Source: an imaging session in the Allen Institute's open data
# The second look: somatostatin cells in visual cortex answer a picture's first repeat sooner and more strongly

Many neurons in visual cortex respond most when a picture first appears and less each time it returns. The inhibitory cells described here have a different order. When one familiar photograph replaced another, they gave a slow, moderate response. When the same photograph came back after half a second of grey, they responded 45% more strongly and reached half their peak about 28 milliseconds sooner. Only then did they begin to fade.

The head start belonged to the picture. A cell that had just been driven hard by a different photograph was as slow as ever. These cells, or the circuit feeding them, therefore hold a brief trace of what was just seen, and they did so in a mouse that had nothing to do but watch.

## The cells and the session

Somatostatin-expressing (Sst) cells are one of the main classes of inhibitory neuron in cortex. From other work, they collect excitation from nearby pyramidal cells, and many return inhibition to pyramidal dendrites. Their excitatory inputs facilitate, growing stronger with repeated use, so that the inhibition arrives with a delay (Stachniak et al., 2023, Journal of Neuroscience). They also inhibit, and are inhibited by, a second class of interneuron, the VIP cells.

Thirteen Sst cells were imaged for 75 minutes in the primary visual cortex of a 144-day-old male mouse. They lay 275 micrometres deep, roughly in lower layer 2/3. The mouse had been trained to lick for water when a flashed image changed, and had seen these eight images in 20 earlier sessions. This was its first passive session, with the spout withdrawn. It sat still most of the time.

Each image appeared for 250 milliseconds, followed by 500 milliseconds of grey. It repeated for typically 12 flashes before another took its place. The hour held 355 changes and 170 skipped flashes. Five minutes of grey screen came before and after, and a 30-second film played ten times at the end.

Activity was read from the calcium indicator GCaMP6f. A "response" below is the rise in fluorescence 100 to 350 milliseconds after a flash begins, as a percentage of resting brightness. That brightness includes background light, and it drifted by up to 30% over the session. All 13 cells responded, with averages from 1.4% to 14%. Every measurement comes from this one mouse.

## 1. The second flash is the strongest

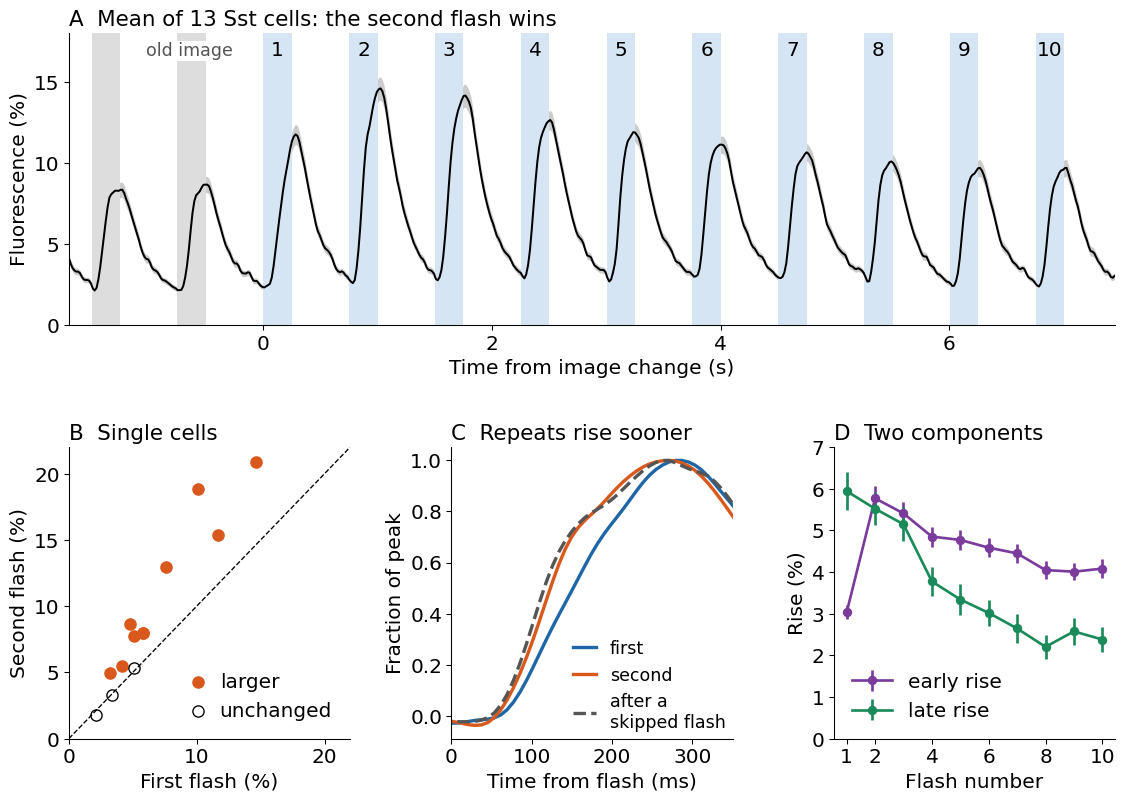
The first flash after a change raised the population's fluorescence by 6.4%, only a fifth more than the last flash of the old image had. The second raised it by 9.3% (panel A). That is a gain of 45%, with a 95% interval of 35 to 57%, over 337 pairs of flashes. All eight images showed it, as did each quarter of the hour.

Ten of the 13 cells gained significantly, by 31 to 87% (panel B). The other three gave about the same response twice. The size of the gain was a stable trait: cells that gained most in the first half hour gained most in the second (correlation 0.88).

A change might simply startle the mouse, so that the second flash meets a more alert brain. But the pupil widened by only 0.6% between the two flashes. The gain was still 43% when the mouse was motionless, 41% when its pupil was also shrinking, 49% when its gaze was steady, and 38% when the brain barely moved under the microscope. Removing all the glow of the surrounding tissue raised it to 57%.

That glow, which should come mostly from the axons and dendrites of many Sst cells, gained only 18% itself. These 13 cell bodies may thus overstate the gain of the wider population, since active cells are the easiest to find and the indicator magnifies bursts. The direction of the effect is firmer than its size in spikes.

## 2. The head start is tied to the image

On the first flash the population reached half its peak at 152 milliseconds. On the second it did so at 123 (panel C), an advance of 22 to 34 milliseconds at 95% confidence. The very start of the response moved by only about 11 milliseconds, so most of the lead came from a steeper rise. Twelve cells sped up, by 19 to 47 milliseconds, as did the responses to seven of the eight images. Bigger did not automatically mean faster. High arousal doubled the first response without bringing it forward.

The simplest account would be that a recently active cell stays excitable, or holds leftover calcium that brightens its next response. The image changes test this, because sometimes the outgoing image was one of a cell's favourites and sometimes one it nearly ignored. Among the ten cells that gained, favourites had been driving responses four times larger. Yet the first response to the incoming image reached half its peak at 156 milliseconds in both cases.

After a favourite, these cells also carried slightly more leftover fluorescence into the first flash than into the second, and the second response was still 32 to 47% larger. Some general carry-over may exist, since a favourite predecessor enlarged the first response by 13 to about 40%. Both ranges reflect how the fading earlier signal is counted. Carry-over from another image bought no measurable speed.

The head start survived a skipped flash, which stretched the grey gap to 1.25 seconds. The cells then reached half their peak at 116 milliseconds, against 111 just before the gap, with little change in size. The gain in size may be more fragile. On the 18 occasions when the second flash itself was skipped, the next response was 18% smaller than the first, although those few first responses happened to be unusually large.

One candidate mechanism is facilitation at the synapses from pyramidal cells. Each image recruits its own set of pyramidal cells, so only that set's synapses would be primed, and a different image would arrive through unprimed ones. This is an inference, and it needs facilitation to last more than a second. Pyramidal cells that themselves fire earlier on repeats, or image-specific inhibition of Sst cells that tires after one flash, could give the same result.

## 3. An early part grows while a late part wears out

The two halves of the response had different histories (panel D). The early rise, up to 100–150 milliseconds, doubled from the first flash to the second. At the tenth flash it was still 36% above where it began. The late rise, from there to the peak near 280 milliseconds, did not grow on the second flash at all. By the tenth it had fallen to 42% of its starting size.

Together these make the hump in panel A. The whole response was back at its first-flash size by the sixth flash. It dropped by 40% between the second and tenth, and it declined in every cell, significantly in twelve. Over about seven seconds, the cells moved from a slow, drawn-out response to a prompt, brief one.

Two opposing processes could explain this: synapses onto Sst cells strengthen within one flash, while the sustained firing of their pyramidal partners adapts over several. The halves need not be separate inputs, since a single burst that starts earlier and shortens would look similar.

Related effects are known. Sst cells in layer 4 respond more to a grating made familiar over days, and the signatures of that familiarity develop within seconds of its onset (Hayden et al., 2021, Journal of Neuroscience). Here every image was already familiar, and the sequence restarted at each change.

The cells did not signal a missing picture. None responded to skipped flashes, and all 13 together produced just three large calcium transients in those 170 gaps. VIP cells in this task ramp up through such gaps (Garrett et al., 2020, eLife). The Sst cells' trace showed itself only when a picture arrived.

## 4. The cells carry the identity of the picture

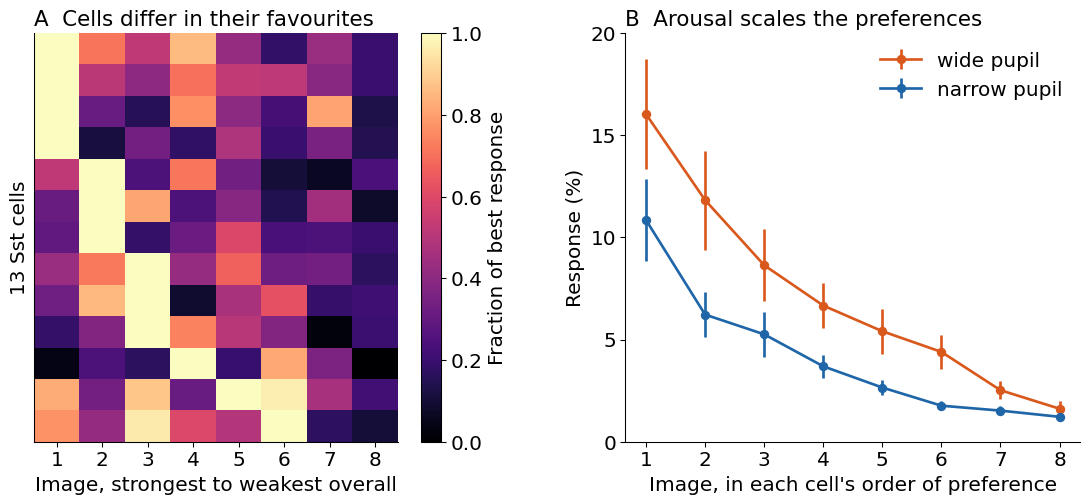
The cells were broadly responsive but far from uniform (panel A). A typical cell reached half its best response for three of the eight images, and gave its worst image 12% of what it gave its best. Six different images were some cell's favourite. One image was poor for all of them, driving no cell above a quarter of its best. Preferences were fairly stable between the two half hours, with a median correlation of 0.79, although only seven cells kept exactly the same favourite.

Different cells' preferences were only weakly alike, with a mean correlation of 0.19. As a result, the responses of these 13 cells to one flash identified the image 53% of the time in held-out parts of the session, against 12% by chance. Accuracy rose from 48% on the first flash to 64% on the second. The cells were no more selective on the second flash, and much of the improvement came from larger responses standing clearer of the noise.

Each Sst cell probably samples its own mixture of pyramidal cells, or its own patch of the visual scene. The photographs were not available for comparison, so the features that the cells preferred are unknown.

## 5. Arousal multiplies the response to flashes

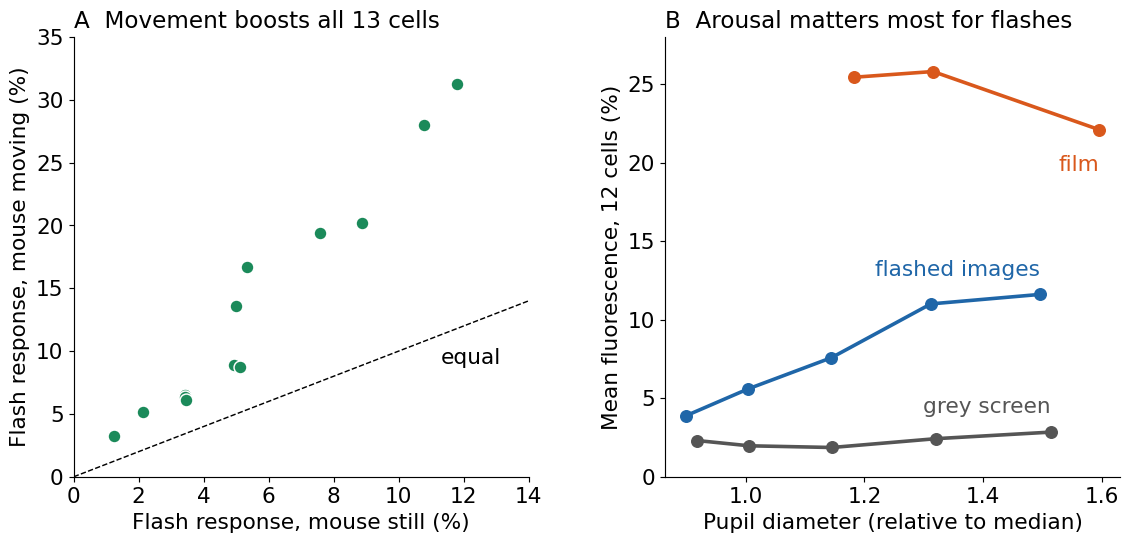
The mouse moved during only 5.6% of flashes, in about 50 short bouts with a median speed of 2 centimetres per second. Even this shuffling raised the response 2.4-fold for the same image and repeat number. Every cell increased significantly, by 1.7- to 3.1-fold (panel A). None was suppressed.

Movement was not required. In the motionless mouse, responses were 2.3 times larger with the pupil in its widest fifth than in its narrowest, and eleven cells followed the pupil significantly. The relation held within each quarter of the hour, so slow drift does not explain it. It remained 1.9-fold with the gaze near its usual position. At equal pupil size, movement added a further factor of 1.6.

Arousal mostly scaled what a cell already preferred, adding much to good images and little to poor ones (panel B of the previous figure). A cell's preferences with a wide and a narrow pupil had a median correlation of 0.88. The cells most sensitive to pupil size also tended to gain most on the second flash (rank correlation 0.68). Those most boosted by movement did not (−0.21), so a shared cause is uncertain.

Arousal did little without a picture (panel B here, which leaves out one unusual cell described below). Movement added 7.1 percentage points to mean fluorescence during the flashes, but only 0.9 on the grey screen. Nor did it add anything on average during the film, when the mouse was already alert and the cells strongly driven.

One well-known circuit model has movement exciting VIP cells, which then silence Sst cells. Other work found that this holds in darkness but fails during vision, when running increases Sst responses to large stimuli (Dipoppa et al., 2018, Neuron). These cells show the same increase during vision, and at very low speeds. Stronger pyramidal drive is a probable cause. Acetylcholine, which strengthens inhibition through Sst cells in brain slices (Obermayer et al., 2018, Nature Communications), may contribute.

## 6. A blank screen leaves them nearly silent, with one exception

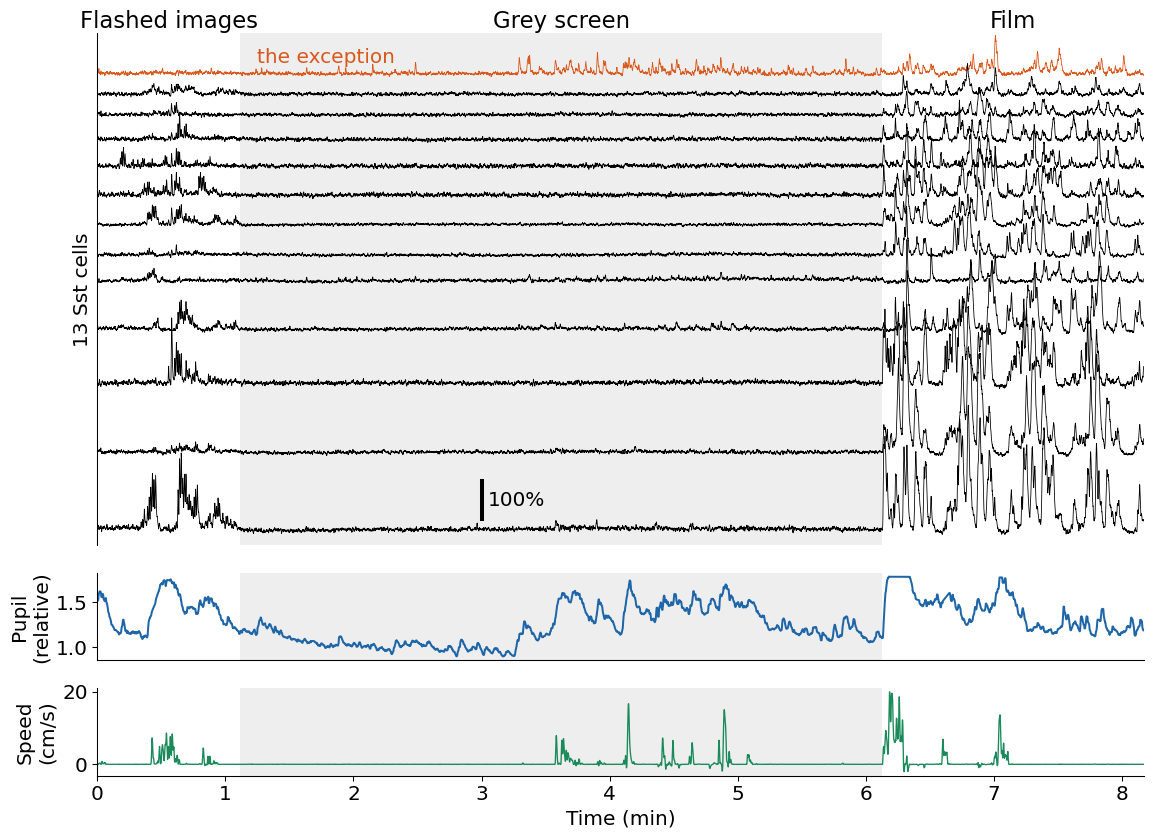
Twelve cells averaged 5.5 large calcium transients per minute during the flashes and 0.2 on the grey screen, or about 12 and 0.3 with smaller ones included. Seven produced no large transient in nine and a half minutes of grey. They stayed nearly flat even when the pupil dilated and the mouse walked, as in the middle of the figure. The indicator can miss sparse or steady firing, so this shows a lack of bursts and does not prove a lack of spikes. The cells seem to need the concerted pyramidal activity that a picture supplies.

Little was shared between cells at rest. Their mean pairwise correlation was 0.05 on grey, against 0.32 during the flashes, which drove them together.

The thirteenth cell, drawn in orange, behaved in the opposite way. It had the weakest image responses and was the only cell that did not speed up on repeats. During the final grey period it produced 41 transients and followed the pupil (correlation 0.57). With the pupil wide, it gave about 13 transients per minute on grey and one per minute during flashes.

The cell sat in a bright mesh of fibres that lit up with it, as did two nearby cell bodies, so the source of its signal is less certain than for the others. The mesh burst about three times a minute during the flashes and about ten times a minute in both grey periods, even the opening one, when the pupil was mostly small. The cell itself gave just one large transient in that opening period, but its share of each burst tripled over the session, probably because the focus drifted.

The source may be a different kind of interneuron, active on a blank screen and quietened by flashed pictures. This mouse line is known to label a few fast-spiking cells (Hu et al., 2013, Frontiers in Neural Circuits), but that identity is only a guess. Inhibition from its Sst neighbours is not an obvious explanation, since the cell was also active during the film, when they were driven hardest.

## 7. The film drives them hardest, and neighbours act alike

The film lifted the twelve typical cells to about 15 separate large transients per minute. Every one of the 13 reached a higher peak at its best moment in the film than for its best photograph at a similar pupil size, by a median factor of three. Cells that barely answered the flashes were therefore capable of large responses. Their time courses were also repeatable, with a median correlation of 0.73 between single showings, against about zero with the timing scrambled.

Much of the advantage could come from duration. The film runs continuously and lets calcium accumulate, while photographs fill a third of the time. At similar pupil size, mean fluorescence was about 2.4 times higher in the film, 26% against 11%. Sustained input should also suit facilitating synapses, but this session cannot separate duration from motion, from lesser familiarity or from the film's coming last.

The film revealed a spatial order. Cells within 100 micrometres of each other had time courses correlated at 0.62, against 0.33 for cells over 200 micrometres apart. The difference survived full removal of the surrounding glow. Preferences among the photographs showed no such gradient (0.23 against 0.20), though eight images make a weak test. Neighbouring Sst cells probably pool overlapping parts of the visual map, so that the same moving object excites them together.

## What this suggests about the circuit

In this patch of cortex, Sst activity depended on which picture was present, whether it had just been seen, and how alert the mouse was. The picture selected the cells, repetition brought them in earlier, and arousal scaled the result.

One possible use follows from the timing. A repeated image would meet prompt dendritic inhibition, while a changed image would have roughly 30 milliseconds more before that inhibition built up. This could help a change stand out, without any cell having to predict it. The idea remains untested here. Pyramidal cells were not recorded, the mouse made no choices, and one session cannot tell whether training created the effect or whether any repeated picture would produce it.

